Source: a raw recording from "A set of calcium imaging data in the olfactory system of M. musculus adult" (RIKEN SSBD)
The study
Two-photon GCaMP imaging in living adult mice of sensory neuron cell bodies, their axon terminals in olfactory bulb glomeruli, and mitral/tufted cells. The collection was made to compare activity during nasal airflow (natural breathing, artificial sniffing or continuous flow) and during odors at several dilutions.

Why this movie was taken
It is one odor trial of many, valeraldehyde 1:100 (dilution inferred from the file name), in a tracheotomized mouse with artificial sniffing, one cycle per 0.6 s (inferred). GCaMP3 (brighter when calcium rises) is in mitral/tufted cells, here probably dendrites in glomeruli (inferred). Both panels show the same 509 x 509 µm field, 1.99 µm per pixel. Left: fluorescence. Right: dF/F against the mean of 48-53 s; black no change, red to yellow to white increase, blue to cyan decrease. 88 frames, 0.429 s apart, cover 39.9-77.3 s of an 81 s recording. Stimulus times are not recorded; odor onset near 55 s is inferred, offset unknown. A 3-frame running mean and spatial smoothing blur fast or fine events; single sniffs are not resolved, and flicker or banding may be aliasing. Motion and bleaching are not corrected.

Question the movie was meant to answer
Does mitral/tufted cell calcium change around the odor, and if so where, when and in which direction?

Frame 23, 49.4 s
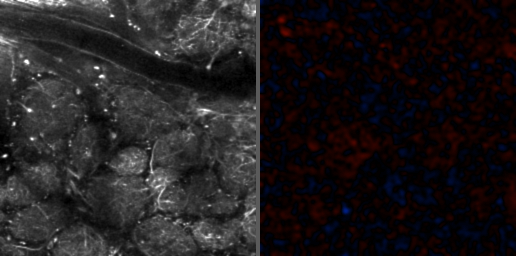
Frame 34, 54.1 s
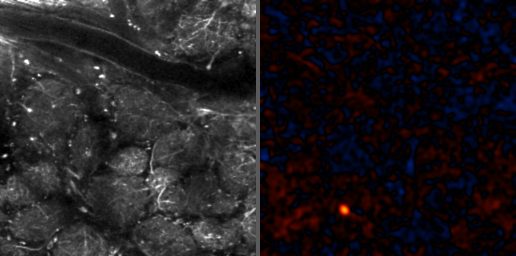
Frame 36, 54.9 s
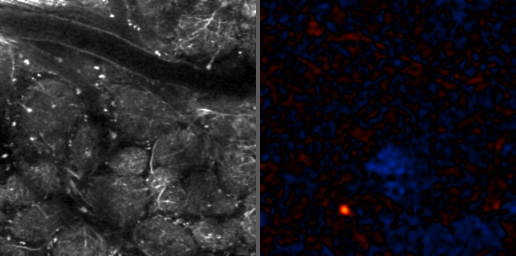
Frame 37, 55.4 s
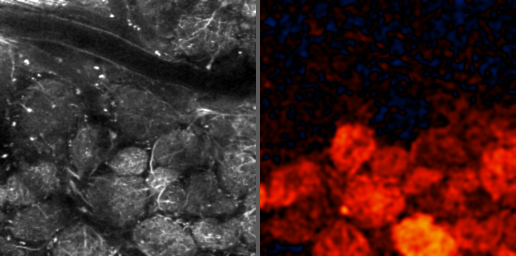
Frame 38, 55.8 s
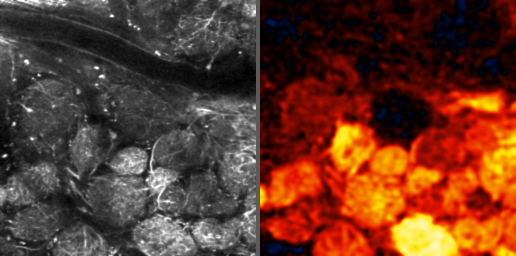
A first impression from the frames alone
The units that followed airflow before the odor are the ones that later fall below reference. My notes found the clearest pre-odor sniff rhythm (aliased to about 1.5 s) in four units. All four later go below reference: tuft and lower-right glomerulus during the odor, oval glomerulus late in the odor, right territory after the presumed offset. The elongated glomerulus barely followed sniffs and shows no comparable deep decrease. Inference: valeraldehyde may suppress an airflow-driven resting level, so airflow coupling could predict the sign of the later response. A simpler reading is a floor effect, in which only tonically active tufts can show a decrease.

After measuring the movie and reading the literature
Odor silences some glomeruli that follow each sniff
In one mouse smelling valeraldehyde, the 4 of 18 olfactory bulb units whose calcium pulsed most strongly with artificial sniffs before the odor were also the 4 that on average later dimmed most, and in 3 of those 4 the pulsing nearly vanished as well.

The tests that would settle the cause (airflow off, continuous flow, an odor-free trial, other odors) were not available. What follows is three trials of one odor in one field of one mouse.

Before the odor several glomeruli pulse with the artificial sniff. A 0.6 s cycle should alias to 0.66 Hz, and the four named units peak there. Corrected for averaging, the pulse is 14-17% of resting fluorescence; the elongated glomerulus is at noise. Row-to-row phase within glomeruli has the sign of an aliased sniff, not of a real slow or 3 Hz rhythm, and image drift is at most 0.4 pixel.

The first reader's association is real. The 4 of 18 units with the strongest rhythm are the only 4 whose mean minimum falls more than 20% below reference. It holds when rhythm and decrease come from different trials (3 or 4 of 4 shared), and on response-blind squares, where 16 of 16 deeply falling 16-pixel blocks lie in the top quarter for rhythm.

It is not a rule for sign. Across 18 units the correlation is weak (rho -0.41, p 0.09). Of 7 units with rhythm above 8%, 4 fall deeply and bottom-middle stays excited; at a -10% threshold two units with almost no rhythm also fall, one of them the elongated glomerulus. Oval is the weakest member: in trial 4 it falls no further than the elongated one.

What happens to the rhythm says more. In tuft and lower-right it is almost gone from about 61 s to the end, and in right territory after the presumed offset, in 3 of 3 trials each; oval and right-hand units pulse on in the same frames. In tuft and lower-right it drops to 4-7% where mean fluorescence drops to 53-55%. Slower and faster fluctuations shrink as well (to 26-45% in the three units), so the loss is not confined to the sniff frequency. Averaging or aliasing is an unlikely cause, since neighbours were processed identically and no displaced peak or second harmonic appears. The excerpt ends at 77.3 s, so recovery is unseen.

The best account for these 3 of 4 units is that sniff-linked activity sustains part of resting calcium, and stops. That is a floor effect with its cause left open; oval does not fit. Airflow as driver and the site of silencing are untested.

Nearest in print, PMC6597857 already reports that suppression shows only when ongoing activity is high. What is left is glomerulus-specific loss of the sniff rhythm. The probable source, Iwata et al. 2017, could not be read.

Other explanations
1. General floor effect (only tonically active units can dim deeply): same family as the best explanation, 0.75 in its simple form. For: 4 of 4 deep falls are in coupled units, only 4 of 7 coupled units fall deeply. Against a brightness-only version: F0 does not predict the fall (rho -0.10).
2. Odor residue from earlier trials, not airflow, drives the pre-odor rhythm: 0.2. For: no odor-free trial; right-hand units keep a raised rhythm after offset. Against: strongly odor-driven elongated and lower-left units have no pre-odor rhythm.
3. Motion, pulsation or breathing: 0.03. For: vessel edge also flickers. Against: whole-glomerulus pattern, drift at most 0.4 px, phase slope.
4. Aliasing or averaging erases a rhythm that persists (alias shifted towards the filter null, or altered waveform): 0.03. Against: neighbours retain it in the same frames; no peak at 0.55-0.72 Hz and no rise in second harmonic in the silenced units.
5. Bleaching or dF/F scaling: 0.02. Against: little-rhythm units near 0.92-0.99 of start.
6. Site of silencing (receptor inhibition, loss of tufted-cell drive, lateral inhibition, depolarization block): cannot tell from M/T calcium.

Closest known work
PMC6597857 (opened, passages) is nearest: M/T cells under artificial inhalation; suppression apparent only when ongoing activity is sufficiently high. Same: floor dependence. Differs: 0.25 Hz inhalation, single cells; no ranking of pre-odor sniff coupling against depth of suppression in the passages read.
PMC8059884 (opened, passages): suppressive M/T calcium responses nearly always come with reduced glutamate signal; reduced excitatory drive proposed. Differs: no coupling-to-suppression ranking in passages read.
PMC7378796 (opened, passages): sniff-locking in M/T GCaMP signals; baseline coupling used to classify mitral and tufted cells.
PMC11908152 (opened, passages): suppressed and non-monotonic M/T glomeruli, explained by inhibition; no sniff-coupling test in passages read.
PMC3610170 (opened, passages): higher resting glomerular fluorescence in awake mice, in line with higher spontaneous activity.
Left as new: glomerulus-specific loss of the sniff rhythm itself after an odor, alongside the drop in resting signal, in 3 units of one mouse. Iwata 2017 not read.

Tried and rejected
Change in rhythm against change in mean F gave r 0.94, but off-sniff frequencies gave r 0.51-0.87: not specific, dropped. Coupling does not predict late-odor dF/F (rho -0.31, p 0.17), post-odor mean (-0.22, p 0.34) or onset peak (-0.18, p 0.45). Rho -0.76 among 13 units that ever fall below reference is post hoc and not used as support. Airflow-off and other-odor tests suggested by the first reader could not be run.

